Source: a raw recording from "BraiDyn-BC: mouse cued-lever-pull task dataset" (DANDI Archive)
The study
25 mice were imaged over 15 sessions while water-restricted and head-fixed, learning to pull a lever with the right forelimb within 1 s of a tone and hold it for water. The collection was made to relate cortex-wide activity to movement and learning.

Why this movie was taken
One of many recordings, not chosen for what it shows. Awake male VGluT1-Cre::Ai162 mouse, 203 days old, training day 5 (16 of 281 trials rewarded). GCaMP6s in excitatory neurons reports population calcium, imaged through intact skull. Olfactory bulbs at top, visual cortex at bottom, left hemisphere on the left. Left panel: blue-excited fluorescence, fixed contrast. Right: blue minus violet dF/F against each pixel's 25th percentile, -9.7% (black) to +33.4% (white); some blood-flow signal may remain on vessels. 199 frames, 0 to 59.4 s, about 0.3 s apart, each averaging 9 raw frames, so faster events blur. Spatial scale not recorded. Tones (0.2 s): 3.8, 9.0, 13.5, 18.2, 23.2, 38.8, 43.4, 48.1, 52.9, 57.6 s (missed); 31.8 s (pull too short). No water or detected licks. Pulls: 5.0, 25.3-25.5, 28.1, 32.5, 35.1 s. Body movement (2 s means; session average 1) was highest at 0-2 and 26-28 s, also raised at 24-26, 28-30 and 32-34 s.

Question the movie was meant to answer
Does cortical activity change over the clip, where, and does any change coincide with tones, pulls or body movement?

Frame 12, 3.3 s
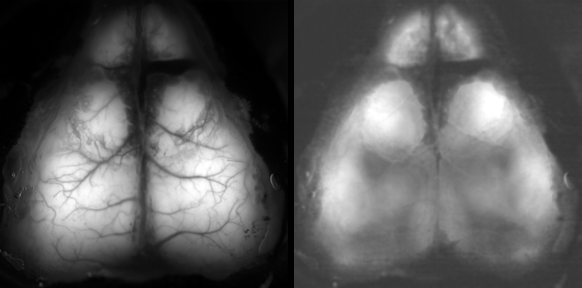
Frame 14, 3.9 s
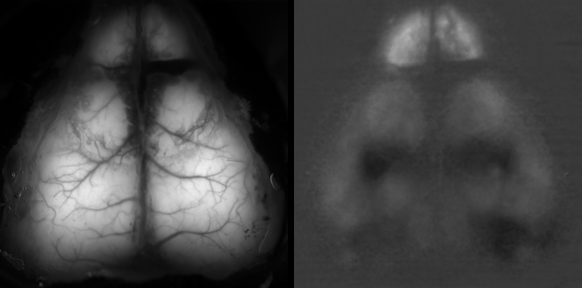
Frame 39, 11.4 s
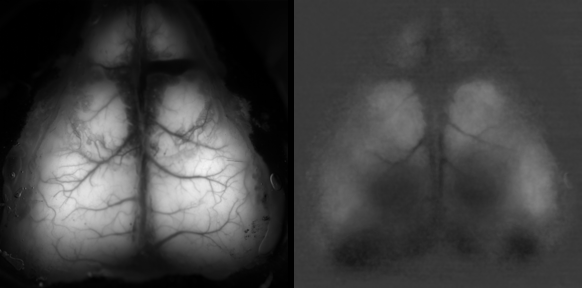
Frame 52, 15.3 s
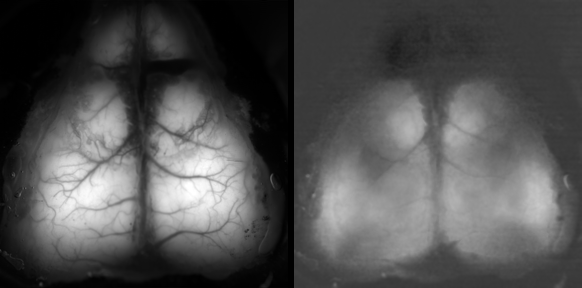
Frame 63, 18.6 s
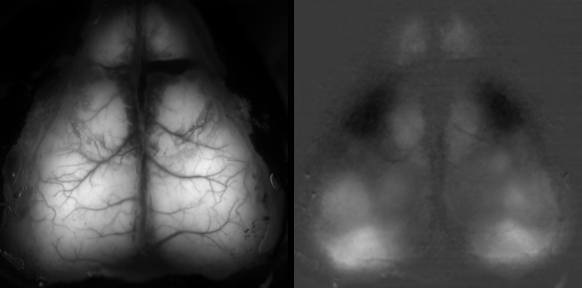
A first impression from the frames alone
Abrupt, stereotyped bilateral bursts that switch on within one frame. At 3.3, 16.8, 38.1 and 56.1 s frontal calcium jumps to near the top of the scale on both sides together with the lateral band, with no pull or clear body movement. Maps and peak levels look alike, although retrosplenial involvement differs strongly. Near all-or-none size suggests a threshold-like network event. Whisking, an arousal burst or an interictal-like discharge (reported in some other GCaMP6 lines, PMC5604087) would each matter for how this line is interpreted.

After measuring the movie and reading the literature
Brief two-sided frontal bursts in a resting mouse
Four times in one minute, the front and side of both halves of one mouse's cortex lit up within about a third of a second and faded within about a second, with no recorded lever pull; a small unfilmed movement is a slightly favoured but untested cause, and an epilepsy-like discharge cannot be excluded.

The tests that would name a cause (face video, pupil, 30 Hz frames, field potential) could not be run. The bursts are seen; their cause is inferred.

In a quiet mouse missing nearly every tone, frontal cortex and a lateral band lit up on both sides at 3.3, 16.8, 38.1 and 56.1 s: 4 of 4 confirmed. M2 reached 24-30% dF/F and had lost 57-72% of its height above baseline by 0.6 s. Two of four clearly switch on within about 0.3 s; the other two build on earlier activity. The step maps are alike (r 0.77-0.94) and symmetrical (0.94-0.98), but up to 6 of 194 ordinary steps resemble them as closely, so this is an ordinary co-activation pattern reached unusually fast, not a map exclusive to bursts. Retrosplenial peaks vary about threefold.

The first reader's all-or-none claim is not supported. Prominence shows a gap on four events, sharpness runs nearly continuously, and a criterion I chose after seeing the bursts returns 6, 4 or 2 frames as its threshold rises.

Processing: averaging nine raw frames blurs and cannot create a fast burst, though it hides true onset and width. A baseline percentile is fixed in time and cannot make a step. The blue panel alone shows the bursts, while the bulbs and image position do not jump, so violet subtraction did not produce them. One 59 s excerpt per session can distort rates and makes absences weak.

Similar sharp events occur in 2 of 5 other movies: clear in VG1-GC#122, borderline in #87; none in the same mouse on day 3 or in two anaesthetised excerpts. In #122, 4 of 5 lie within 0.5 s of a pull (p=0.04-0.06), yet 15 of 20 pulls have none. In the main mouse 0 of 5 pulls give one and M2 falls with body load. I therefore lower a small unrecorded movement to 0.45. Brief spontaneous whisks are documented.

An interictal-like discharge (0.28) fits size, brevity and antero-lateral symmetry in PMC5604087, the nearest paper opened. Against it stand the authors' stated negative check, graded sizes and a rate just below that reported. Quiet-state or arousal activity without movement gets 0.21; tone anticipation, a post hoc pattern (4 of 4 before tones), 0.05.

What remains new is only a few examples in VGluT1-Cre::Ai162 excerpts. Prominence against width at 30 Hz over whole sessions, aligned to the existing 100 Hz face video, is the next test.

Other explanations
1. Interictal-like discharge, 0.28. For: large, brief, bilateral, antero-lateral, weak in visual cortex, no overt behaviour, as in PMC5604087; Ai162 is a tetO-GCaMP6s, tTA2 line; brief high-prominence peaks also in #122; pull coupling there could be a discharge-driven twitch. Against: source authors report no such activity; 4 in 59 s (0.07 Hz) is below >0.1 Hz; retrosplenial size varies about threefold; sharpness grades (39, 32, 28, 25, 19, 18, 16) and criterion count changes with threshold; none on day 3; the same map occurs in ordinary steps. Needs LFP: not available.
2. Arousal or quiet-state network event without movement, 0.21. For: disengaged clip, M2 higher when load is low, none in the engaged day-3 excerpt. Against: bulbs do not rise at onset; post-burst cortical fall p=0.07, absent at 38.1 s. Needs pupil: not available.
3. Tone anticipation, 0.05. 4 of 4 precede a tone by <1.6 s (chance 1.2; p=0.01), but window chosen afterwards and the tone-triggered mean of M2 shows only a broad level of about 9-10% before tones.
4. Lamp, motion, splice or display artefact, 0.01.

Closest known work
Nearest: PMC5604087 (opened). Same: large brief bilateral antero-lateral widefield events, weaker in visual cortex, judged by prominence and width. Differs: mainly Emx1-Cre/Ai93; Slc17a7-Cre;Ai95 0/7, Slc17a7-Cre;Camk2a-tTA;Ai93 1/5; Ai162 not in the table; LFP support. Left as new: only an example of brief large bursts in a few VGluT1-Cre::Ai162 excerpts, cause unknown. PMC13326863 (opened): brief spontaneous whisks with body twitches; auditory cortex, not this map. PMC11136495 (opened by search words): twitch and whisk epochs, includes CaMKII-Cre x Ai162, two-photon; searches for 'epilep'/'interictal' gave no passage. PMC6510533 (opened): bilateral ongoing fluctuations, M2 seemingly more bilateral when passive. PMC9671502 (opened by search words): lever-pull widefield, Ai93/Ai94. PMC6086366 (Daigle 2018, Ai162): not in the open collection, not tested.

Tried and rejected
All-or-none size: not established, n=4; prominence gap but near-continuous sharpness, and count 6, 4 or 2 by threshold. Unique stereotyped map: no, up to 6 of 194 ordinary steps match as well. One-frame onset for all four: 2 of 4 clear. Post-burst suppression: p=0.07. Tone anticipation: post hoc. Pull-driven in this mouse: 0 of 5 pulls. Scaling with body load: opposite sign. Licks in #122: 2 of 8, at chance. Artefact: excluded as far as the blue panel, background, shift and saturation allow.

